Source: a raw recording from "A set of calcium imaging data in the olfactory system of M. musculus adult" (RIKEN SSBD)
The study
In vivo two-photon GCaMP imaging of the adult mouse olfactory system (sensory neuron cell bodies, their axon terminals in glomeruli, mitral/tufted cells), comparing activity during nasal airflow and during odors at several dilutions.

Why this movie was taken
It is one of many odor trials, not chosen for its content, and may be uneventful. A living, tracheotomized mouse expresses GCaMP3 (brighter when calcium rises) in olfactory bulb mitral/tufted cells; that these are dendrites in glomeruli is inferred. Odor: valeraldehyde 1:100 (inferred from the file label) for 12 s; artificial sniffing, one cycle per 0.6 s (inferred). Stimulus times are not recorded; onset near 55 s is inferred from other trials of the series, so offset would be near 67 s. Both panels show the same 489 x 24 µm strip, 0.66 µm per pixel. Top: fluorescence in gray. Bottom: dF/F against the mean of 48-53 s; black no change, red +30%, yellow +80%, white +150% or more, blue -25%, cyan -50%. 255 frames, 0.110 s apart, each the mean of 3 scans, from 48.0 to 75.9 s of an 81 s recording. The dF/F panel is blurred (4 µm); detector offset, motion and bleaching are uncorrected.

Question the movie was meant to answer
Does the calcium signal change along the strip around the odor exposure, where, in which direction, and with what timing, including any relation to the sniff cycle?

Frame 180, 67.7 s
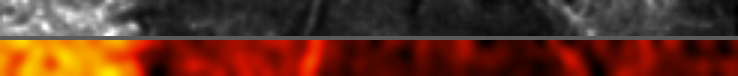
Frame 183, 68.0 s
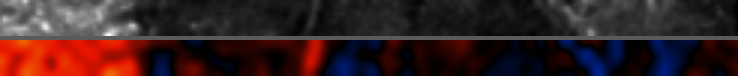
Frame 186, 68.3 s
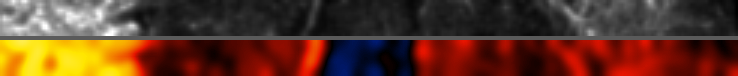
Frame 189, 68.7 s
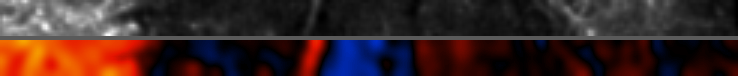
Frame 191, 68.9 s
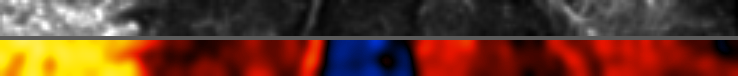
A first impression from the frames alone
Excitation collapses at the inferred odor offset, then rebuilds over about 3 s with no new stimulus expected. Calcium signal past the gap falls from about 53% to 9-12% within one sniff (67.1-67.7 s) and is near baseline at 68.0 s. It then climbs sniff by sniff to crests near 55% by 70.7 s, about its late-odor level, and stays at 43% or more to 75.6 s. The tuft makes a shallower dip and overshoots. Monotonic odor washout with linear drive should give only a decay, so a dip followed by regrowth needs something more. Candidates are receptors or axons driven into block or adaptation that recover while residual odor remains, release from presynaptic or local inhibition, or a change in flow or valve state. The arbor's rhythm continues through the dip, which argues against a missed sniff. The earlier notes treat this mainly as a rebound; its collapse-then-rebuild shape is the less expected part.

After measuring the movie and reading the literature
Smell response drops at odor end, then returns
In all four repeats from one imaged strip, when the odor probably ended, one patch of a mouse's smell-processing tissue fell nearly quiet for about a sniff and then climbed over two to three seconds to about its earlier activity, while the patch beside it stayed silent; the cause is unknown.

First, what could not be tested. There is no nasal odor record, blank trial, lower dilution or axon-terminal movie, so the cause of this event is open, and the inferred odor offset is only inferred. The source paper was not reachable.

The observation itself is solid. In one territory just right of the dark gap, calcium follows each artificial sniff during odor, falls almost to baseline, and climbs back over several sniffs. As 0.6 s means, late odor/minimum/peak are 146/26/155% in this movie and 97/3/125, 103/-2/108 and 103/-2/108% in the three repeats: 4 of 4 trials, one strip. The same measure inside the odor period never exceeds 7 points, against 94-110 at offset, and the independent color panel agrees. Exact percentages depend on the display floor; a modest pedestal reproduces the first reader's numbers.

Neighbors behave differently in every trial. Territory A, across the gap, drops below baseline and stays there. The left tuft dips shallowly and then exceeds its late-odor level. The dim region does not return. The arbor keeps its rhythm, images at the dip correlate above 0.99 with late odor, and shifts are negligible, so neither a missed sniff nor movement explains it. Averaging would blunt the dip, not create it.

The interpretation is partly supported: monotonic washout with linear drive cannot give a dip and return, but whether odor washed out monotonically is unknown. I lean, weakly (about 35%), toward a fast fall to residual odor acting on adapted inputs. In its favor, B and tuft respond 30-50 ms before A at onset in 4 of 4 trials, below the 110 ms frame interval. Several measurements count against it. The sniff peak after offset is 74-110 ms later than during odor, but that is simply the pre-odor airflow phase again (within 28 ms), so airflow-paced drive explains it as well. Adaptation strength does not predict which regions return, and the bright strand starts late yet returns. A toy adaptation model made the dip too shallow in 3 of 3 trials. A change in odor delivery or flow at the valve remains a serious rival, since rise times overlap between tuft and B.

The nearest paper I opened, PMC8474650, reports 28 of 500 mitral/tufted glomerular measurements with both on and off responses. Left as possibly new is the sniff-resolved shape: an excited territory that goes quiet and rebuilds beside one that stays silent. I call it a well-repeated new case of a known kind, in one strip, with mechanism undetermined.

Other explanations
1. Delivery or flow changes at the valve switch (odor dips and returns, or flow changes), about 20%. For: onset of the dip is shared; rise half-times overlap across tuft (0.66-0.99 s) and B (0.77-1.10 s); arbor level rises after offset in 4 of 4. Against: A stays silent, although a weak return could spare a less sensitive A. Not excluded.
2. Persistent post-odor activity or excitability, paced by airflow rather than by residual odor, interrupted at offset, about 15%. For: rebound phase matches the pre-odor airflow phase in B and tuft, 4 of 4. Against: the size of the rhythm is far above pre-odor (B 47 against 8-9 points in the main movie), which needs a large gain or tonic drive.
3. Local or presynaptic inhibition at offset, then release, about 15%. For: A goes below baseline; B falls with a similar initial time course to A. Against: inhibition alone does not supply seconds of sniff-locked drive; may add to the others.
4. Receptor-neuron block or self-antagonism at 1:100, relieved as dose falls, about 12%. For: tuft overshoot, 4 of 4. Against: relief alone predicts a rise first, not a near-complete fall in B. Needs dilutions.
5. Missed sniff or imaging artefact, about 3%: arbor rhythm intact, images at dip and late odor correlate 0.993-0.996, lateral shift at most 0.2 enlarged px, 4 of 4.

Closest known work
Nearest: PMC8474650 (opened, passages). Two-photon mitral/tufted glomeruli: 438/500 measurements return to baseline after odor removal, 28/500 show both an on and an off response, 2/500 an off response; complex dynamics were not seen in their input measurements. Same: on-plus-off glomerular output. What may be left as new: the sniff-resolved near-complete fall and return to late-odor level beside a silenced neighbor, and return of the sniff peak to pre-odor phase. I did not view their example traces, which might include a similar shape.
PMC3578271 (opened, passages): OFF juxtaglomerular cells (3%) and glomerular regions (2%); rebound spiking follows odor inhibition, not excitation.
PMC4219419 (opened, passages): occasional mitral off-responses, none in almost 1000 external tufted cell-odor pairs.
PMC3610170 (opened, passages): apparent offset responses from sniff bursts in awake mice; here the rhythm is fixed.
PMC5719977 and PMC7335155, opened, passages: background adaptation and mixture antagonism; not this offset shape.
PMC11908152, PMC4585128: opened, no match for the searched offset words.

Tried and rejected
- Missed sniff: arbor rhythm intact, 4 of 4.
- Motion or focus: image correlation at the dip 0.993-0.996 in tuft and arbor, shift at most 0.2 enlarged px, 4 of 4. Small axial shifts confined to B are not measured, but cannot easily give opposite signs in A and B.
- Projection, averaging and excerpting: each frame is the mean of 3 scans and my 0.6 s mean smooths the dip, so true dips are if anything deeper; unsmoothed sniff crests show it too. The excerpt ends at 75.9 of 81 s, so the end of the rebound is unseen. Display floor changes percentages, not shape. Single-plane neuropil mixing could leak some A signal into B; A is below baseline during the return, so leakage cannot create it.
- Withdrawn from my first version: 'B is the most strongly adapting region' (B2 adapts more); onset lead '30-60 ms' (it is 30-50 ms for B and tuft); later phase as evidence for weaker odor (it equals the pre-odor phase).
- Pure-washout model: worse fits in 3 of 3 trials, but with bound-limited parameters and one bad local minimum, so it excludes little.

